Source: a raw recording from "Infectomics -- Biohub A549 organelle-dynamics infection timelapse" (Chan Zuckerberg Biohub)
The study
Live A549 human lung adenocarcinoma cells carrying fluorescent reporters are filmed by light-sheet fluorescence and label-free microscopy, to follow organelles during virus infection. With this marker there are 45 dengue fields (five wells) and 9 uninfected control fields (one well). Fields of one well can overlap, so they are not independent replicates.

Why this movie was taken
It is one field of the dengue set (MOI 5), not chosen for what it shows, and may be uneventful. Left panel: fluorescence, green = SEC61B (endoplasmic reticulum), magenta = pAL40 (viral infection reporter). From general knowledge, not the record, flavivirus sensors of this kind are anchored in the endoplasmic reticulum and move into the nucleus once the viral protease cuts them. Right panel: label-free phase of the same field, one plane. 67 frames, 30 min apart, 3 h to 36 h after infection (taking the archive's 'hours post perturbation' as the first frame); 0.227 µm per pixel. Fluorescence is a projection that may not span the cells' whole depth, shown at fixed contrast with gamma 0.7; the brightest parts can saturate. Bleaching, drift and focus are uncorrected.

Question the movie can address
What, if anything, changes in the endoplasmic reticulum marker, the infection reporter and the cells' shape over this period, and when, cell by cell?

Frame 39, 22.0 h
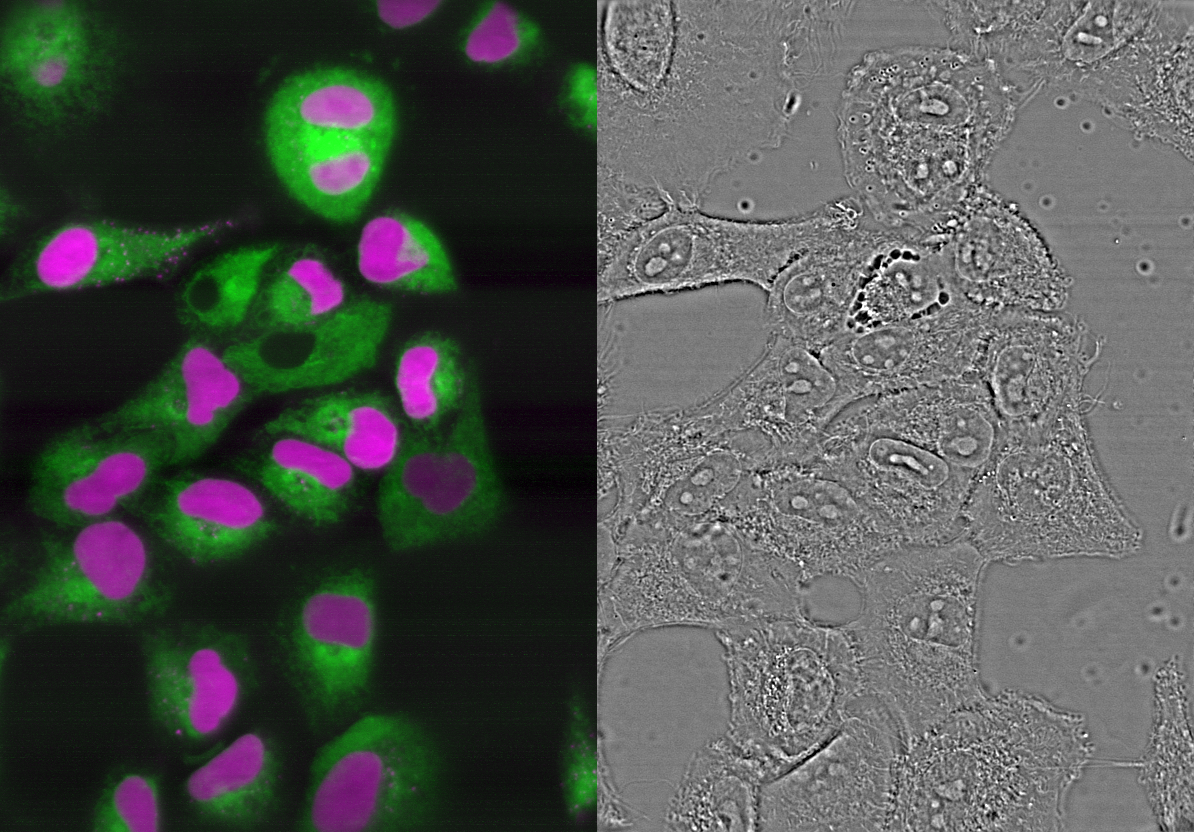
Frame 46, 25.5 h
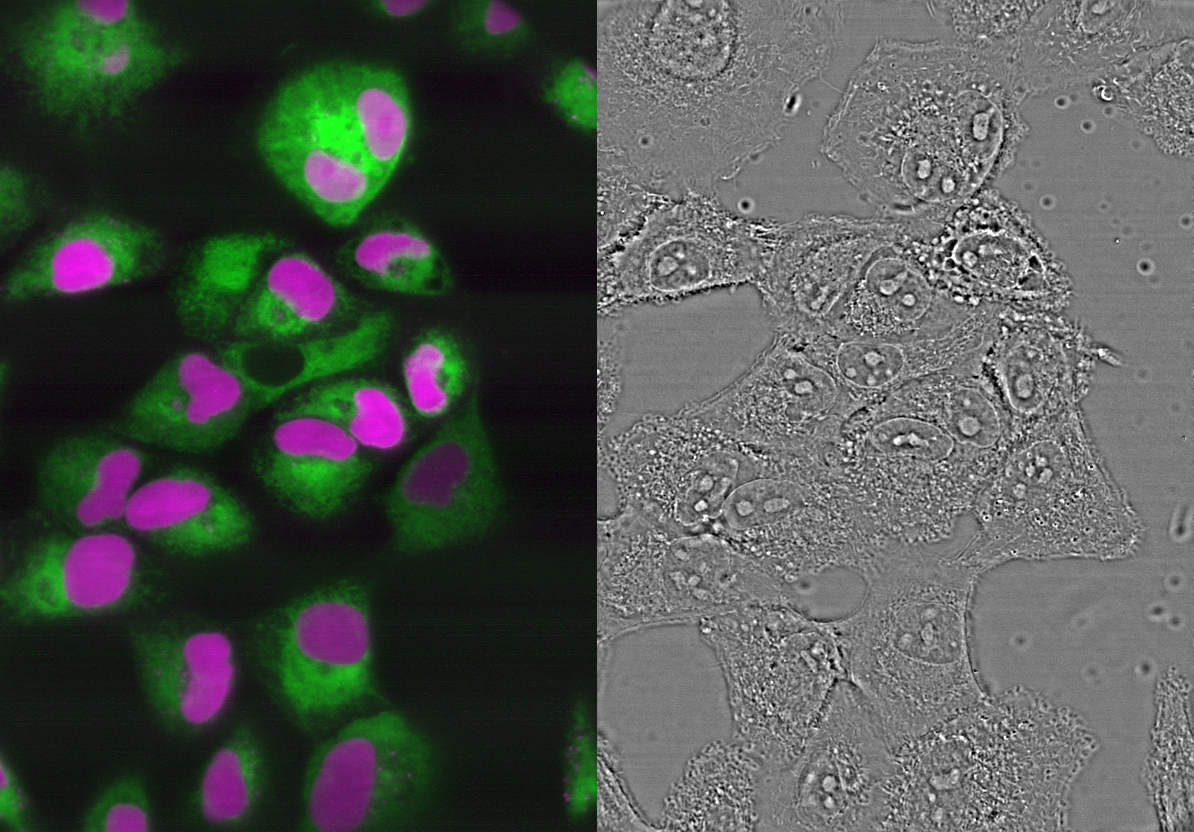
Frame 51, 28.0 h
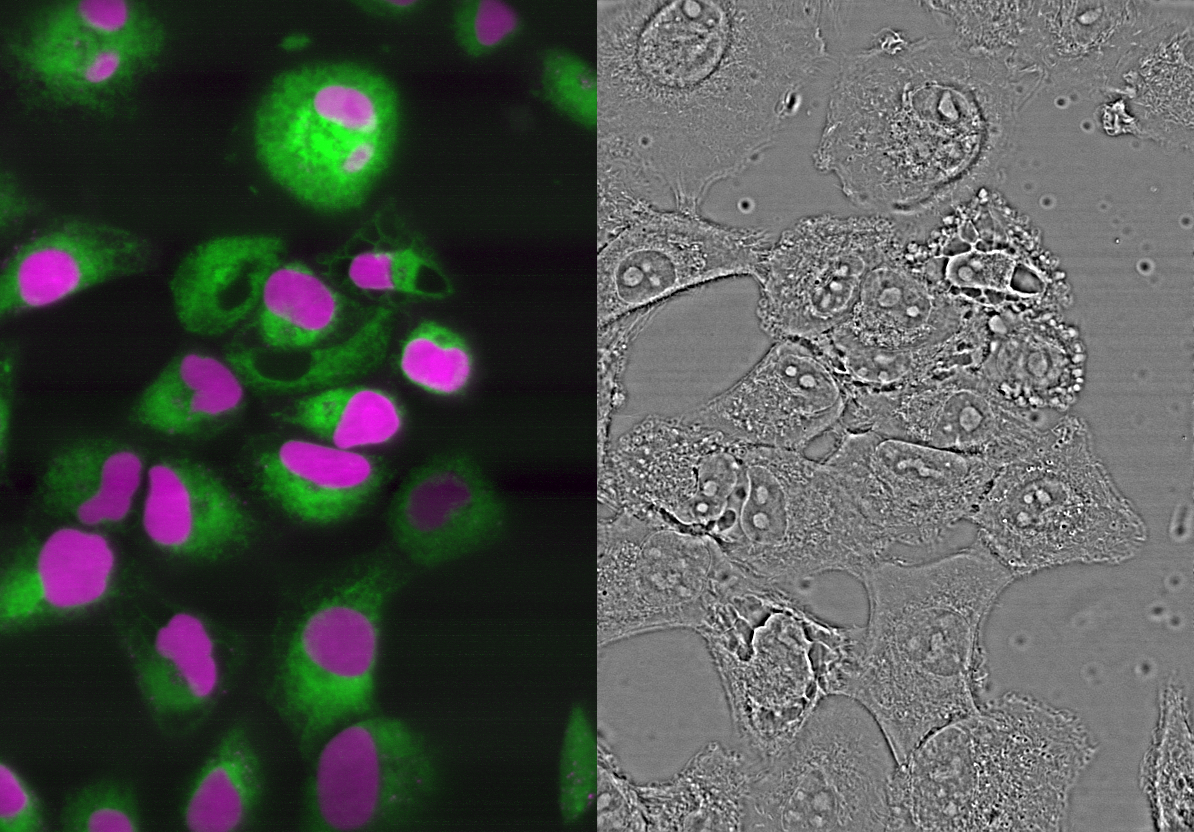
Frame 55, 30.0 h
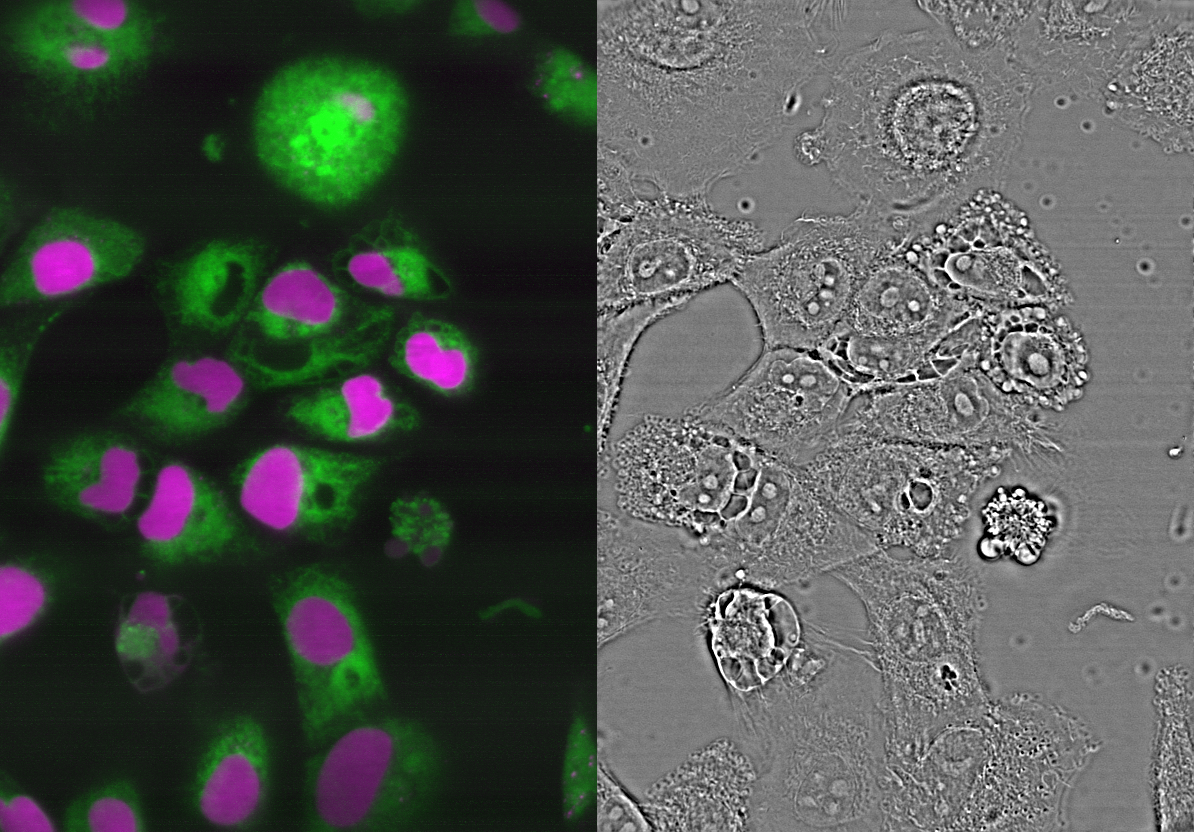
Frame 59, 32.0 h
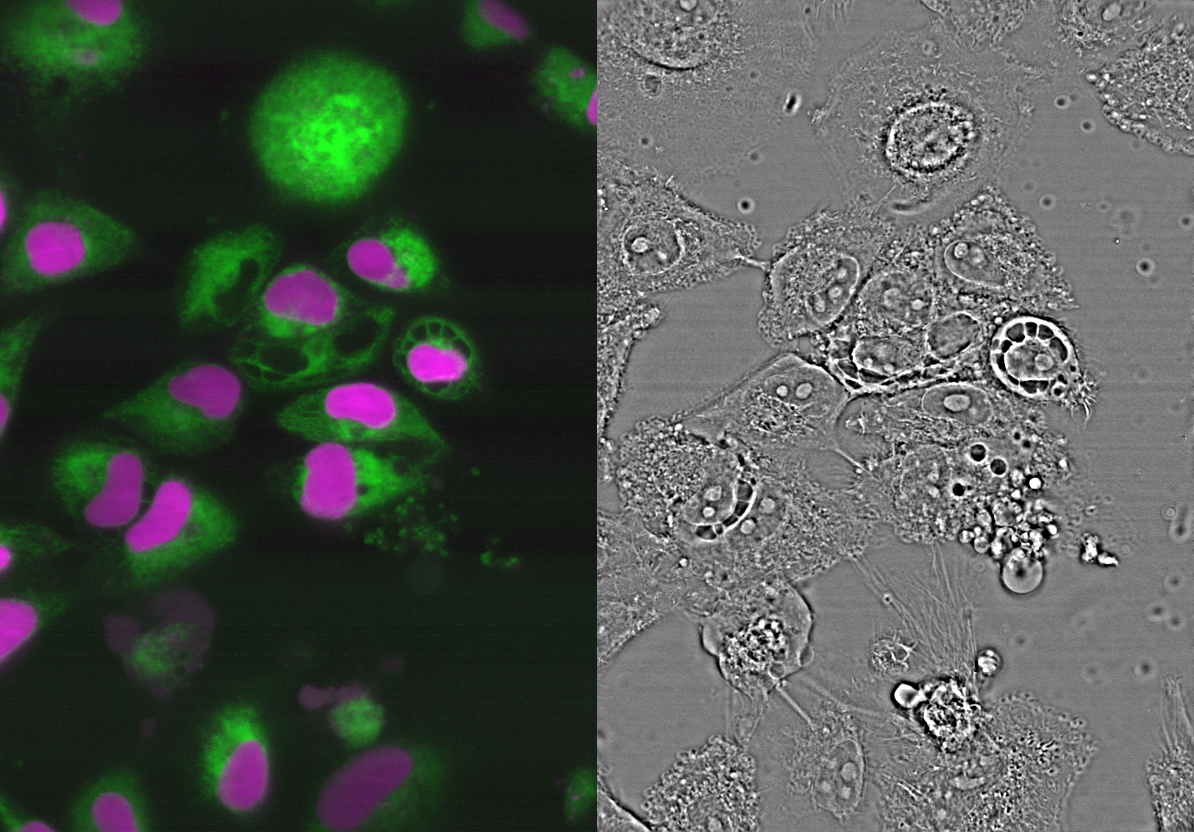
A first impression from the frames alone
Large SEC61B-edged compartments form and then clear within hours in cells that reported protease activity. Seen: the uppermost switched cell fills with dark compartments from 21.5 h and is smooth again by 25.5 h. The upper-right cell is partitioned by thin SEC61B strands at 26-29 h and then flattens. The far-right ring is present at 32 h and gone by 33.5 h. Known: flavivirus vacuolation is usually described as a step toward paraptosis-like death. Inference: here it looks like a recoverable, perhaps osmotic or membrane-balance, state. Recovery in three live cells is the unusual part.

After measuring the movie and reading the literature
Bubble-filled dengue-exposed cells sometimes empty out again
In dengue-exposed lung-cell cultures, 8 of 13 cells that were seen to fill with large watery compartments lost them again within about 2 to 6 hours, but 2 of those 8 collapsed soon afterwards and only one was watched for as long as 10 hours.

First, what could not be tested. There are no z-stacks, no lumen or fluid marker, one control well, and little follow-up after clearing. Cause and mechanism therefore stay open.

What is seen: between about 21 and 36 h, cells in this dengue-exposed field fill with watery-looking compartments. In the uppermost switched cell small vesicles appear at 21.5 h outside a compact perinuclear mass, enlarge and seem to merge by 24 h, and are almost gone by 25.5 h. The dark area goes from 11.5 to 104 and back to 23-31 um2, and the cell stays flat for the remaining 10.5 h. The upper-right cell follows (24, 108, 32 um2), clear by about 31.5 h. The far-right cell does not recover: its largest compartments go, but it stays rounded and blebbed with dark gaps. So 2 of the 3 named cells hold.

Three unlisted cells widen the picture. One lower-left cell clears, its neighbour disintegrates, and a central cell without nuclear reporter vacuolates and does not clear. The last cell contradicts the title, though it may be infected and lack a working reporter.

Over three dengue wells, 8 of 13 closely viewed vacuolated cells clear: 3 of 6 here, 3 of 5 in A3, 2 of 2 in B3. The cells were picked by eye and some are sisters. B2 showed only small round perinuclear vacuoles, which one uninfected field has too. Honeycomb was seen in 0 of 2 control fields. Two of the eight collapsed about 1-3 h after clearing; most of the other six have only about 1-5 h of follow-up. Clearing is thus common among the cells viewed, while lasting recovery is shown for one cell over 10 h.

Could the recording have produced it? Phase is a single plane and fluorescence a projection that may miss depth. Agreement of both channels and progressive shrinkage argue against it but do not exclude it. Evidence against the reading: the first cell's curve rises again late, probably from its touching neighbour, and SEC61B contrast around the dark areas is absent in some frames.

SEC61B strands fit dilated ER, but equally ER between swollen endosomes, as in BK polyomavirus infection. The nearest opened paper on dengue is a review that lists it as inducing vacuoles presumably from the ER and separates transient from irreversible vacuolation. The key Zika time-lapse paper could not be opened, so priority is not claimed. What is left as new is the per-cell time course and mixed outcome: a new case of a known kind.

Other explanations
(a) One-way vacuolation leading to death. FOR: 1 of 13 disintegrates while vacuolated, 2 of 8 collapse soon after clearing, and short follow-up may hide more. AGAINST: cell 1 stays flat 10.5 h after clearing, cell 2 about 4.5 h. That vacuolation usually precedes death on a longer time scale: about 45%.
(b) Exit from the imaged plane. The phase is one plane and the fluorescence a projection that may not span the cell. AGAINST: both channels agree, vesicles shrink progressively, nucleus and cytoplasm return in focus. About 8%.
(c) Extracellular pockets between or under cells. FOR: spaces along borders in the central cell, the lower-left pair and the A3 sister cells. AGAINST for cells 1 and 2: many small vesicles start inside the cytoplasm and SEC61B strands cross them. About 8% for those two.
(d) Ordinary vacuoles, culture stress or phototoxicity. FOR: small round vacuoles come and go in a control field and in B2. AGAINST: no honeycomb in two control fields filmed alike. About 20%, since there is one control well.
(e) Reporter or SEC61B overexpression: no dose test; low.

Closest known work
NEAREST OPENED: PMC5342458 (opened in part), review. Same: vacuolation can be transient or irreversible, osmotic effects underlie the transient kind, dengue and West Nile viruses induce vacuoles presumably of ER origin. Differs: in the passages read, viral vacuolation is classed as irreversible (SV40 excepted) and no per-cell clearing in dengue is described. What is left as new: only the time course per cell, clearing in 8 of 13 selected cells with mixed later fate.
PMC11581322 (opened in part), BK polyomavirus. Same: virus-induced transient vacuolation, no gross cytopathic effect, ER lying between vacuoles. Differs: other virus and cells, early and uptake-driven, endo-/lysosomal, ER-lumen marker negative.
PMC6971992 (opened in part), review citing Monel 2017. Same: time-lapse of ER-derived vacuoles in a flavivirus. Differs: Zika, described as ending in paraptosis-like death.
PMC7508361 (opened in part), Zika in myoblasts: paraptosis-like vacuolation, no clearing in the passages read.
PMC5470047 (Monel 2017): could not be opened; its time-lapse may show clearing.
PMC8121593 (abstract only): vacuolation of monocytic phagocytes with dengue.

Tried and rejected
Field-wide thick-dark-area score: dengue fields reach about 190-370 um2 late and controls mostly stay below about 120 (one early control peak near 170); it includes borders and debris, so it is not a vacuole count. Per-cell regions leak between touching cells. Tracking of the dying lower-left cell ends at frame 55 and that of the clearing lower-left cell jumps after frame 60, so those fates rest on the images. SEC61B in versus around dark areas cannot decide ER origin: thin cytoplasm between any vacuoles would also be positive, and the contrast is absent in some frames. A planned non-vacuolated neighbour as per-cell negative control was not output. The counts are by eye, one reader, unblinded. Not tested: delay from reporter switching, the other control fields, well A4. Cells 1 and 2 look like sisters of one division at about 15-16 h in the supplied overview, and two A3 cells are sisters, so cells are not all independent.

